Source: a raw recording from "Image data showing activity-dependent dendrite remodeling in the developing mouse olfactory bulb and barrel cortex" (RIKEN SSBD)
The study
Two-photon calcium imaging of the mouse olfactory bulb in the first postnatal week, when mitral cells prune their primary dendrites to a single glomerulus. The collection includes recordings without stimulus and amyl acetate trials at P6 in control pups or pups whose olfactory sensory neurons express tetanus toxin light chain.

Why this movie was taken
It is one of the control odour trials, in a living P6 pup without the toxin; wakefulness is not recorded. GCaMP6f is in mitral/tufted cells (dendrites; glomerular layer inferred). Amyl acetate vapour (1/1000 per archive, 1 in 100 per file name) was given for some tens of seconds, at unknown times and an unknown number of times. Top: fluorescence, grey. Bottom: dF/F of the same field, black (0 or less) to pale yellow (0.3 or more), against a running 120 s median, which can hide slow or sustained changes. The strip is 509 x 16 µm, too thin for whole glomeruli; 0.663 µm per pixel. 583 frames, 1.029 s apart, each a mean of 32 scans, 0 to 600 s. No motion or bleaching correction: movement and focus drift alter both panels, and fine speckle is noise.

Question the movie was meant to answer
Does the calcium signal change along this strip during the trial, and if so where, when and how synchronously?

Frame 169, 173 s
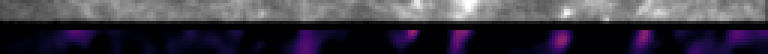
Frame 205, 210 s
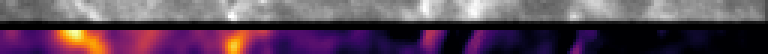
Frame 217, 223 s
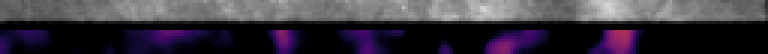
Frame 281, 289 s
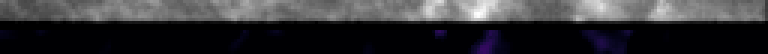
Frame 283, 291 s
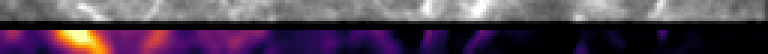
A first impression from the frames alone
A second, split ensemble: two separated dendritic patches brighten together while the dendrite between them mostly does not. The sheets show the same two places raised together at 171, 359-360, 441, 542 and 563-566 s. Note 16 describes a similar pair at 512-514 s. The second bright profile and the neuropil beside it stay weak or dark in most of these frames. The notes treat each case as loose recruitment outside the group, but the repeat of the pair suggests one functional unit that is not contiguous in this strip. Inference: both patches could belong to one glomerulus that curves out of the thin strip. They could also be two glomeruli sharing input, or a P6 mitral cell still holding dendrites in two glomeruli. The last would bear directly on pruning. Tissue slips add sharp bands at both places, so the broad parts of the signal are the safer evidence.

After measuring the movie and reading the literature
Two coactive patches, but no distinct split unit
Two spots about 100 µm apart in one newborn mouse's olfactory bulb often brighten together (18 of 35 counted episodes), but in 15 of those 18 a neighbouring active group joined in, and the tissue next to the dendrite between them rose in all 18, so the pair is not shown to be a separate split unit.

The tests that would decide the interesting reading, a full field or volume and sparse labelling, cannot be run on this strip. The tests that can be run do not favour a separate split unit, though not all point the same way.

The reader saw two neuropil patches brighten together, outside the recurrent group, with the dendrite between them mostly dark. The coactivity is real. Drift is oblique and nearly as large as the strip is high, so I rebuilt the field as a mosaic and compared frames at the same displacement. Both patches rise in 9 of 9 listed frames while the far end rises in none. Displacement explains at most 4% of either trace. Of 35 episodes, 18 involve both patches, 6 only the near one and 11 only the far one.

"Outside the group" fails: the group is active in 15 of the 18 joint episodes. "Dark between" is half right. The bright profile stays below threshold in 10 of 18, but the neuropil beside it rises in 18 of 18. The profile's baseline is about twice that of the patches, which shrinks its dF/F; in absolute terms it changes 0.45 as much as the far patch. A partial dip remains.

Is the pair special? With the group quiet, the two share 11 of their top 30 frames against 2.6 by chance, but the near patch shares 10 with the dendrite and 15 with the neuropil beside it, and the far patch 12 and 13 with its neighbours. After removing the group, the adjoining left field and the far control, the patches correlate at 0.25 and the near patch with the dendrite at 0.26. Against me: without removing the left field the values are 0.52 and 0.30, and raw correlation favours the pair in 29 of 36 region placements. That field adjoins the near patch, so removing it may be too strict.

Could processing have made this? I worked from the grey panel, so the 120 s median and 4 µm blur of the lower panel did not. Averaging 32 scans into 1 s can make successive events look simultaneous, and the thin strip can cut one structure in two. Scattered light is untested.

Two sister movies respond every 117 frames, so I infer odour pulses 120 s apart; the pair at 498-499 falls in one. Removing these windows leaves the correlation at 0.64.

Patchwork glomerular activity after P3 is already described (PMC11873734). The two-glomerulus cell is untested and, by anatomy, would be a minority case (PMC7756102). The best reading, for this one pup, is neighbouring domains with partly shared activity.

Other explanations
Percentages are judgement. (1) One glomerulus curving out of the strip, 8%. For: joint frames above chance; at 527 a bright lower edge runs from B towards M. Against: A alone in 6 and B alone in 11 of 35 episodes. Needs a full field. (2) Two domains sharing a specific input, 7%. For: partial A-B 0.52 after G and C2. Against: other partners are as strong. (3) Odour drive: not the main cause. Image0007 responds at frames 35, 150, 267, 385, 500 and Image0006 at 35, 150, 268, 384, 502, so I infer pulses every 120 s. 498-499 falls in such a window. Dropping windows leaves A-B 0.64. (4) Motion or focus, about 5% for the broad signal: R2 <=0.04, flat C2. Sharp bands are displacement. At 429-430 the strip moved one pixel in x and y, so that A-only case is less safe. (5) One mitral cell with dendrites in two glomeruli, 2%: no test possible without sparse labelling; about 90% of mitral cells are mature type at P7 and the immature type is gone by P5 (PMC7756102). (6) Scattered or out-of-focus light, or fast propagation, 8%: zero lag at 1 s sampling cannot separate them.

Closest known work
Nearest: PMC11873734 (opened). Same: patchwork activity of mitral/tufted glomeruli after P3, in vivo GCaMP6f. Also unpublished P6 ex vivo data where partial GABA-A block restores synchrony. Different: no coupling between separate patches described. What is left as new: only a weak, non-exclusive coupling of two sites in one strip. PMC7756102 (opened at passages): single-cell anatomy, no activity. PMC10644373 (opened at passages): glomeruli per mitral cell at P4 and P6, numbers not seen. PMC5890244 (opened at passages): diverse responses of sister cells in awake mice; different age and method. PMC10448113 (abstract only): multi-glomerular cells in Xenopus.

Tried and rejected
X-only registration left false bands; replaced by an x-y mosaic. A combined script returned its picture but no text; split into checks. Other movies: registered ranges are x -7 to 4 and y -4 to 4 pixels, no frame at the x limit; their alignment scores were not printed, so dip counts are rough. Odour as the main cause: rejected. No exact duplicate neighbouring frames and no odd/even pairing. Saturation: at most 0.33% of pixels in any row. First draft error: it said drift exceeds the strip's height; y drift is about 14 µm against 16 µm nominal.

